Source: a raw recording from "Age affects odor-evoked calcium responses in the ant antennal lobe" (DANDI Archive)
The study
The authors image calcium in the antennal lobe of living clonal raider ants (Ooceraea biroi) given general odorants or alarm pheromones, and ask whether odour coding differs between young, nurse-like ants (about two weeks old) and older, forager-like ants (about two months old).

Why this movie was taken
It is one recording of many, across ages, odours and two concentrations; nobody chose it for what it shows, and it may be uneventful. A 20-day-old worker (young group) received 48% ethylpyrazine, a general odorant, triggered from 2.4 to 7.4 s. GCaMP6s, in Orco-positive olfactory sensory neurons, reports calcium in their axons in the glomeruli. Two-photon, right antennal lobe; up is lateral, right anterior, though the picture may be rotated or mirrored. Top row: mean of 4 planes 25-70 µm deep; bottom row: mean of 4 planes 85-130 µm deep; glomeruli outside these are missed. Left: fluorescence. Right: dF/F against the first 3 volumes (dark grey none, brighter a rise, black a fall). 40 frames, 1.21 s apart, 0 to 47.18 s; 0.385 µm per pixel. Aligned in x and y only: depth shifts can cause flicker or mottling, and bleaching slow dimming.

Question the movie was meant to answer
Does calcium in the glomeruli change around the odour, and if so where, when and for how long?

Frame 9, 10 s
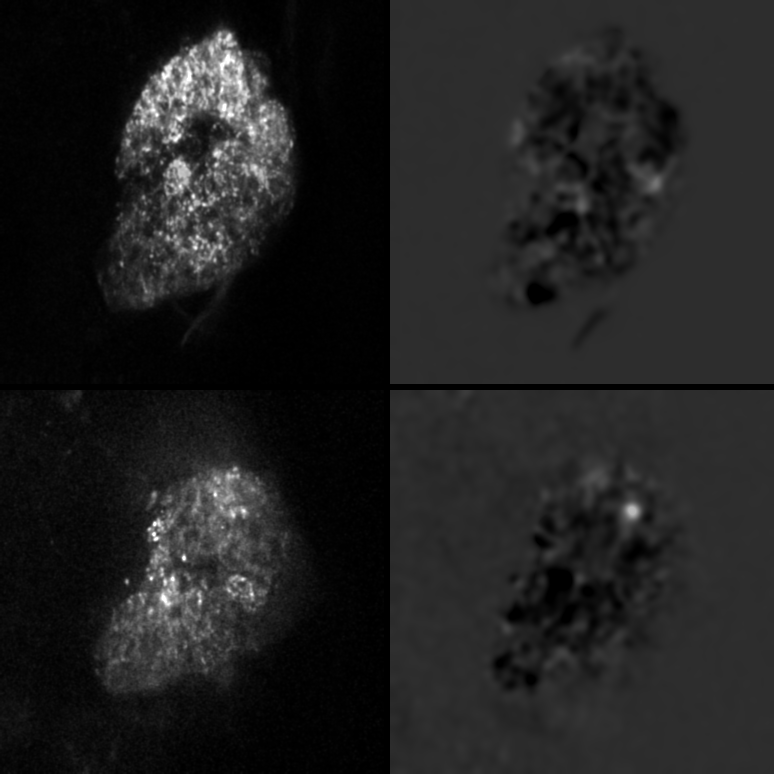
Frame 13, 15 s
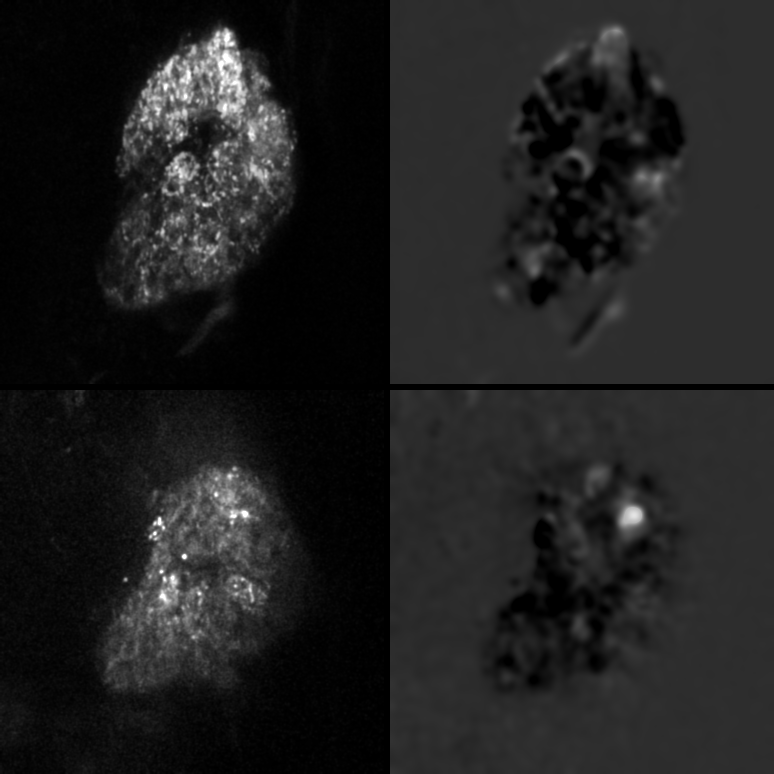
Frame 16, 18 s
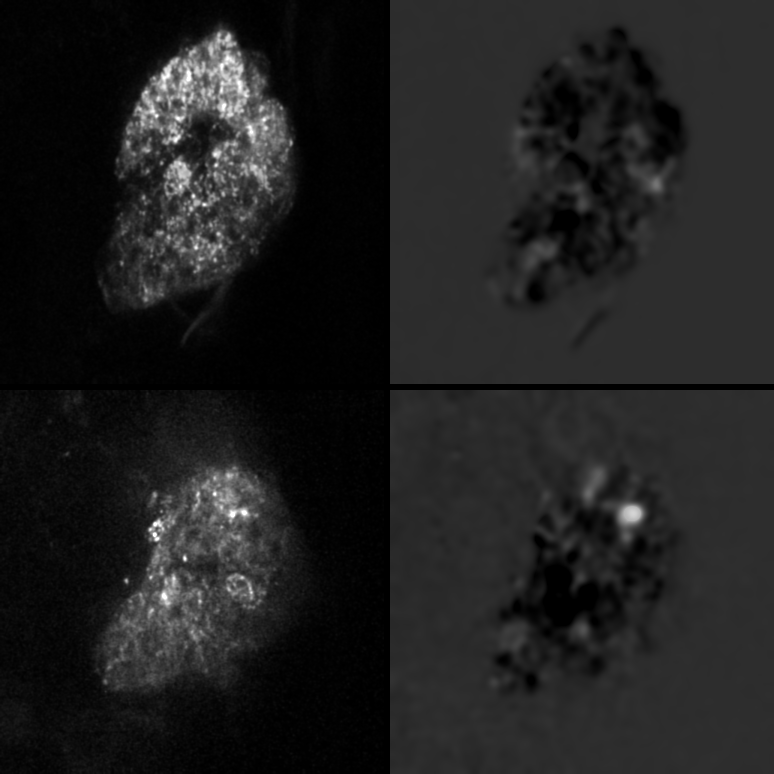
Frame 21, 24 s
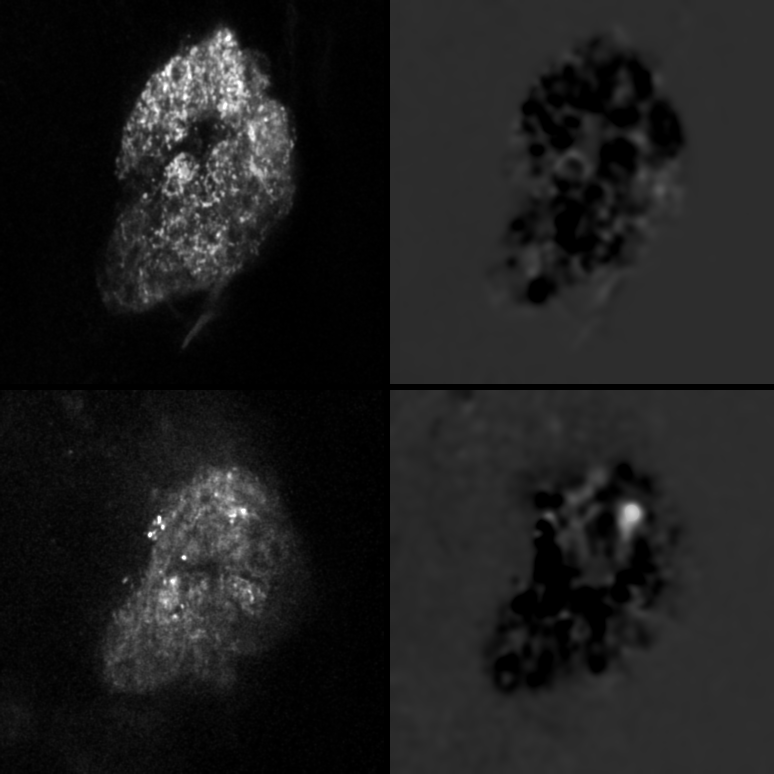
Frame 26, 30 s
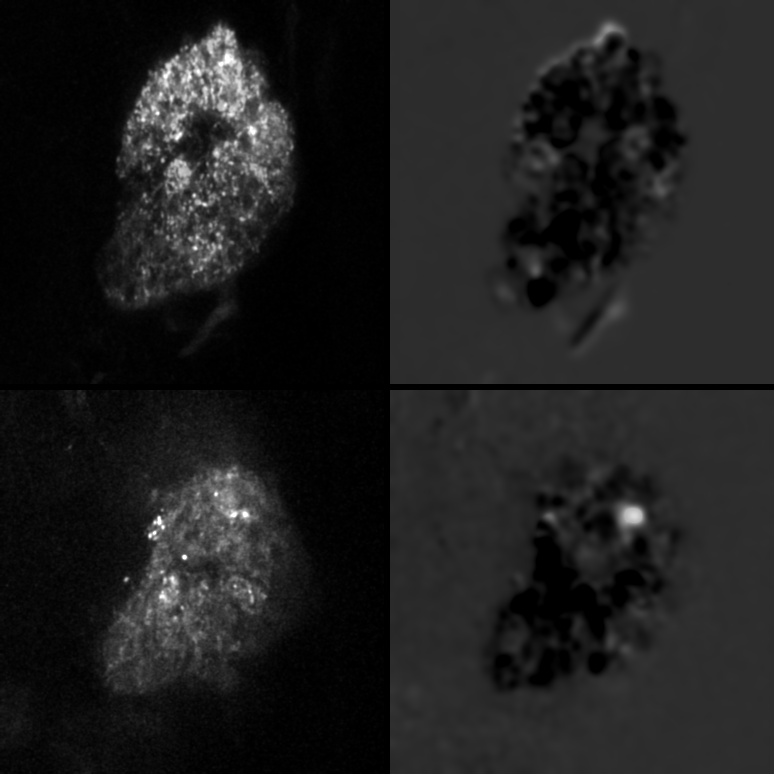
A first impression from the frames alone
One glomerulus stays calcium-loaded for about 40 s after a 5 s ethylpyrazine pulse. Seen: the terminals' GCaMP6s signal rises from 7-8 s, holds about 115-155% above start until 30 s and is still about 75% up at 47 s. It returns to the same place after the whole-lobe shift at 34 s. Known: GCaMP6s decays in seconds, and in flies some ligands keep a receptor neuron firing for minutes. Inference: one receptor type is held active by slow ligand release, or its terminals clear calcium slowly. Ordinary lingering odour at a very sensitive receptor, or a lasting depth offset, could also contribute.

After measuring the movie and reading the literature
One ant smell-glomerulus stays lit after the odour
After a five-second puff of ethylpyrazine, a small spot in an ant's smell centre stayed brighter for about 40 seconds, and a similarly placed spot did so in two of three ants, but whether odour lingers or the receptor keeps responding was not tested.

The cause of this response cannot be settled here: no odour sensor, solvent-only trial, pulse series or reference dye is available. What can be settled is that the response is there and that a similarly placed one recurs.

In a 20-day-old clonal raider ant, ethylpyrazine brightens one small deep patch of receptor-neuron axons. It starts to rise near 6-7 s, reaches +130-160% by 13-16 s and is still +86% over the last five volumes. It declines slowly; without clipped pixels the decay constant is 45±7 s. It is the only site in this movie still above +50% at the end, and two weaker responders fade to near baseline.

At the same relative place a strong, lasting response appears in 3 of 4 ethylpyrazine movies, from 2 of 3 ants. The third ant shows none, and neither do the movies of 4-methyl-3-heptanol (same ant) and 3% ethanol (another ant). Matching is by position only, and in the second ant the bright structure is a longer strip, so it may not be the same glomerulus.

Depth motion is the main worry. Structure decorrelates late in the clip, the spot's later fluctuations follow it in part, and the ethanol movie has a lasting bright spot over shifting tissue. Averaging four planes could let such motion shape the late level. It is unlikely to make the rise, because local structure still matches baseline then.

The reader proposed slow ligand release at one receptor, or slow calcium clearance. The second trial in the same ant weakens both. There most of the deep lobe responds, this patch is the strongest site earliest, and its persistence is 6th of 13 sites. That fits a very sensitive receptor in lingering odour. But the stronger trial decays faster, 26 against 45 s, which lingering odour alone does not predict, and the second ant's site does not decline at all. I give lingering odour about 45% and receptor-specific persistence about 25%.

The paper counts ethylpyrazine-responsive glomeruli but plots the time course of six others; its one note on slow decay concerns 3-hexanone in old ants. The nearest paper opened finds prolonged receptor-axon calcium in flies, within a 20 s recording. What is left as new is an ant case of about 40 s at a recurring position. All three repeats per ant, single planes, solvent trials and an odour sensor would decide it.

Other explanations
1. Receptor-specific slow ligand release or sustained firing (about 25%). For: it alone persists in the main movie, and the matching site in rec_16044724 does not decline. Against: tau 26 vs 45 s at one site in one ant; average persistence in rec_16040335; absent in one of three ants; matching by relative position only, and the rec_16044724 site is a strip about 15 µm long, not two puncta.
2. Slow calcium clearance in these terminals (about 10%). For: fly receptor axons keep calcium more sustained than spiking. Against: the decay differs between two trials.
3. Depth change (about 15% as main cause; probably a contributor late). For: late decorrelation, the 0.42 correlation, and the ethanol movie's persistent site (0.58 at the end, peak about +1.1) over shifting structure. Against: local structure still correlates 0.87-0.90 with baseline while the spot rises; the site recurs at one place with one odour.
4. Clipping or bleaching (under 5%). Clipping lengthened the apparent decay (56 vs 45 s) but did not create the rise.

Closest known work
Nearest: PMC5960692 (opened). Fly receptor-axon calcium; a median 27% of ORN responses are 'prolonged', though in most glomeruli positive responses reach baseline within the 20 s recording. Same: axonal calcium outlasting odour. Differs: fly, other odours, PID-checked pulses, suction. Left as new: an ant, ethylpyrazine, about 40 s, at a recurring lobe position.
PMC6581506 (opened): fly ORN-terminal calcium sustained under continuing odour while firing adapts. Differs: odour present throughout.
PMC3499765 (opened): receptor type shapes fly OSN dynamics. Differs: spikes, pulses up to 2 s.
PMC11265976 (source, opened): slower 3-hexanone decay in PGb of old ants. Differs: odour, glomerulus, age.
'Minutes of firing in flies' was searched for and not found; a lead from memory. The authors' earlier ant imaging paper was not found (the id I guessed was not available).

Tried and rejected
Display artefact: the rise is in decoded fluorescence as well as dF/F. Projection: each panel is a mean of 4 planes 15 µm apart, so it dilutes a single-plane response and can admit a structure moving into one plane; the average cannot by itself make an odour-linked rise, but depth motion through it can shape the late level. The 8-bit excerpt clips the core and lengthens the decay; corrected in a check. Baseline of only 3 volumes: SD 0.03, too small to matter. Whole-lobe brightening: lobe mean falls. Fixed slow clearance: decay differs between trials. Chance site: in the three positive movies the site's window is in the top 2-5% of lobe windows, not in the others. Not run: single planes, solvent trials, the third ethylpyrazine repeat; none was offered.

